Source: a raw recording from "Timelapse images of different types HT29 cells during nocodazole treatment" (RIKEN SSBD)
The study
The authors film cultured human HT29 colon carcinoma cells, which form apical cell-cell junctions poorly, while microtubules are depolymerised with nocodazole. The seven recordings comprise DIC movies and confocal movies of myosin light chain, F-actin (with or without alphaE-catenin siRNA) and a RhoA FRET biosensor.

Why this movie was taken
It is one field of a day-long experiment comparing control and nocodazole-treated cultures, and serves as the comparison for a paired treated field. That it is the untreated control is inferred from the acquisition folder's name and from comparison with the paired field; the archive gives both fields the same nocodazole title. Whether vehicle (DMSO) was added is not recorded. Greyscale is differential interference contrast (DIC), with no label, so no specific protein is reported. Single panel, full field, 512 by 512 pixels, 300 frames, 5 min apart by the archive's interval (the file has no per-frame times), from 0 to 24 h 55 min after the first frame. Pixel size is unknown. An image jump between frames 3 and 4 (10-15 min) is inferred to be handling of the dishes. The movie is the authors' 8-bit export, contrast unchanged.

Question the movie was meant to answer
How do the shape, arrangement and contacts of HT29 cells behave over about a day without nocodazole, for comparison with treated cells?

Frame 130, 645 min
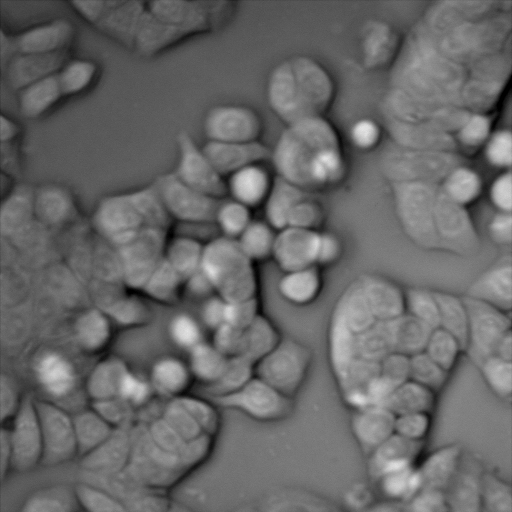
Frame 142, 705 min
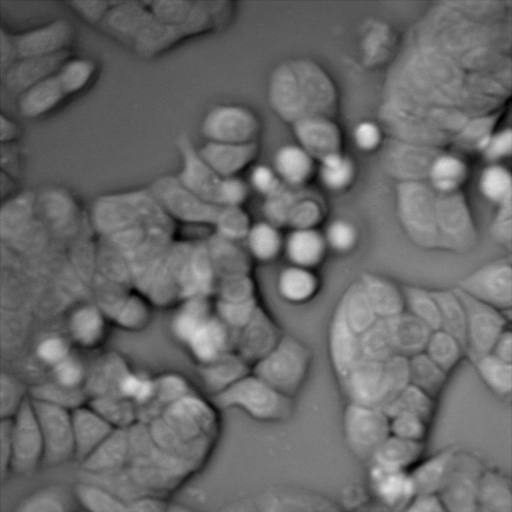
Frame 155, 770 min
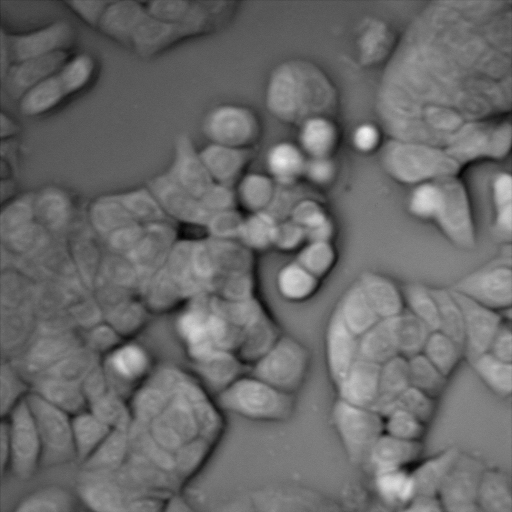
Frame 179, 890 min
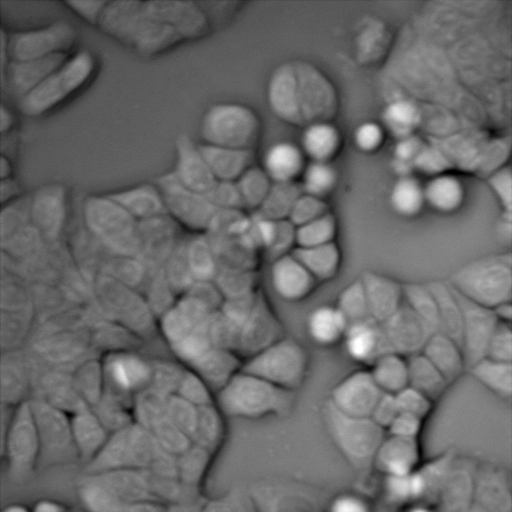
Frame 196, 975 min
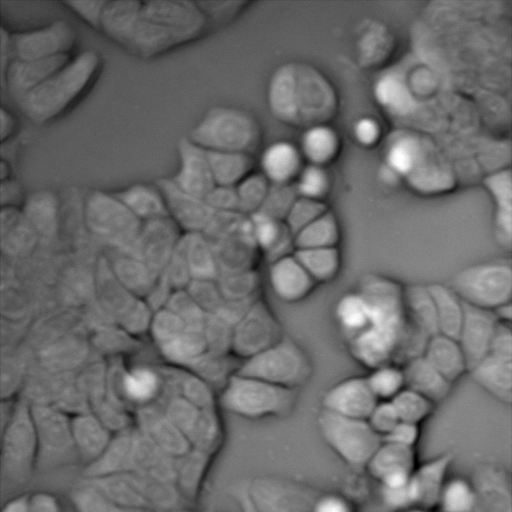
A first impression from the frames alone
Three cells from one collapsed dome round together and never respread for about 13 h. Seen: the dome of the central island's upper cells breaks up at 645-655 min into a tapered cell, a ball and a bright lobed cell. The tapered cell is also a ball by about 720 min. Three smooth, bright balls then stay close together to 1495 min with no clear division, respreading or fragmentation, while cells a few diameters away round, divide and flatten within hours. Inference: the shared origin suggests a shared cause, such as loss of substrate anchorage, mitotic arrest, or a stable mutual contact that replaces spreading. Known: apoptotic cells usually bleb and shrink within hours, so smooth persistence for so long is not typical of apoptosis.

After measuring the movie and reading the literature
Three neighbouring cells stayed round for hours
In a presumed untreated dish of colon cancer cells, two neighbouring cells suddenly pulled in to balls about an hour apart, beside a third that had rounded up nine hours earlier, and none of the three visibly flattened again during the last 13 hours of the film.

What the claim most needs cannot be tested: DIC shows neither cell-cycle state, viability nor attachment. The two proxies tried, diameter and texture change, did not decide.

HT29 cells normally round to divide and then flatten. One neighbour rounds at frame 98, splits at 107 and its visible daughter is flattening by 112-118. Bright-ball tracks in this field last a median of 0.88 h. The triad is an exception, and its persistence is real in 3 of 3: L, R and B are followed to the last frame, for 14.0, 12.8 and at least 16.8 h. L and R move in steps of at most 4 px with almost no missing frames, so they were not replaced, and I saw them neither divide nor respread. B is less certain before frame 145, where another cell overlaps it.

The shared origin is wrong. Only 2 of 3 rounded from the dome: L at about 650 min and R at about 720 min, each within 5-10 min. B, the 'bright lobed cell', was a spread cell that rounded at 90-105 min and then sat at the tapered cell's edge for nine hours. One collapse cannot be the common cause of three, though a local trigger for L and R remains open. Mutual contact is unlikely, since centres stay 41-43 px apart and diameters are 23-34 px.

Of 68 tracks, 7 exceed 6 h: the triad, a ball round from the start, two lobed bodies in or on the layer, and one clear further case in the upper right colony that retracts at about frame 200 and stays round for 8.2 h.

Failed re-adhesion is my preferred reading, by a small margin. Mitotic arrest fits the sizes on rounding and resembles the balls under nocodazole, which the paper attributes to blocked mitosis. Dying fits the late change: between frames 206 and 300 L narrows from 33.5 to 27.0 px and R from 30.6 to 26.1 px, and both brighten; short-lived balls do not brighten, though late ones are few. B may have divided early.

Projection does affect this: a single DIC plane hides height, produced the lobed look of B, and could hide a daughter beneath it. It does not produce the persistence of L and R. Frame jumps at 4 and 276 match no onset. No second control field exists, and control status is inferred.

The nearest paper opened, PMC8124513, reports spontaneous detachment and failure to settle in SW620 and other lines. What is left is two HT29 cells staying round in place for about half a day: a new case of a known kind.

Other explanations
1) Spontaneous mitotic arrest or failed mitosis, about 25%. For: diameters on rounding (L 31-34, R 30-31 px) overlap 3 control mitoses (31.6-36.2 px) and B was 34.5 px; a dividing neighbour also rounds within one frame; nocodazole balls last as long. Against: no plate or furrow seen, and the one division timed locally took 45 min. Not excluded.
2) Dying or dead cells staying in place, about 25%. For: L and R lose 15-20% of their diameter and brighten between frames 206 and 300, as do the lone ball (21.0 to 18.1 px) and the upper right ball (30.4 to 28.0 px). Short-lived balls show no late brightening (contrast 128, 127, 131, but only 4 tracks in each late window), so a whole-field illumination change is less likely to explain it. Against: no fragmentation. Texture change (5-6 grey levels) did not separate triad, lone ball and short-lived balls.
3) Stable mutual contact holding three cells round, under 5%. Centres stay 41-43 px apart, more than the 23-34 px diameters, and 1 similar ball stays round without such a group.
4) Tracking swap, focus or display artefact, under 3% for L and R; higher for B before frame 145.
Unresolved: whether B divided at frames 24-60 with a daughter hidden; its later size is like 1 known daughter (25.6 px).

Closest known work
Nearest: PMC8124513 (opened at passages), spontaneous detachment in SW620, C33a and HeLa. In time-lapse of C33a and SW620, most or all floating cells arose during or just after division while still rounded; one or both daughters could fail to settle; floating cells were viable and could reattach. Same: untreated cancer culture including a colon line, cells failing to respread. Differs: other lines, cells float free, viability tested. Left as new: only that in HT29 two cells, L and R, stayed in place as balls for about 13-14 h with no visible division.
PMC10165398 (opened at passages): interphase HeLa cells round actively after partial loss of adhesion (Accutase) and can respread. Differs: enzyme-induced, over minutes.
PMC5705652 (opened at passages): HT29 cells round and fail to complete mitosis under nocodazole. Same line and round shape; differs by drug.
PMC12609888 (title and abstract opening only): floating cancer cells become non-proliferative; other lines.

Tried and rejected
- Texture change as a sign of life: no useful separation of triad, lone ball and short-lived balls.
- Diameter as a test of mitosis: L and R overlap control mitoses.
- Illumination drift as the cause of late brightening: short-lived balls do not brighten, but with 4 late tracks per window this is weak; the two lobed bodies gave no consistent support either (one, track 181, went from contrast 157 to 123).
- First radial-edge diameters were noisy where cells overlap, mainly for B before frame 145; contour-based values replaced them.
- Lifetime comparison with nocodazole is only a detector check: of tracks of at least 15 min starting by frame 228, 24 of 88 last 6 h or more, against 7 of 64 in the control. Tracks can be fragments and are cut off at the movie's end.
- Searches found no direct report of such cells in HT29.

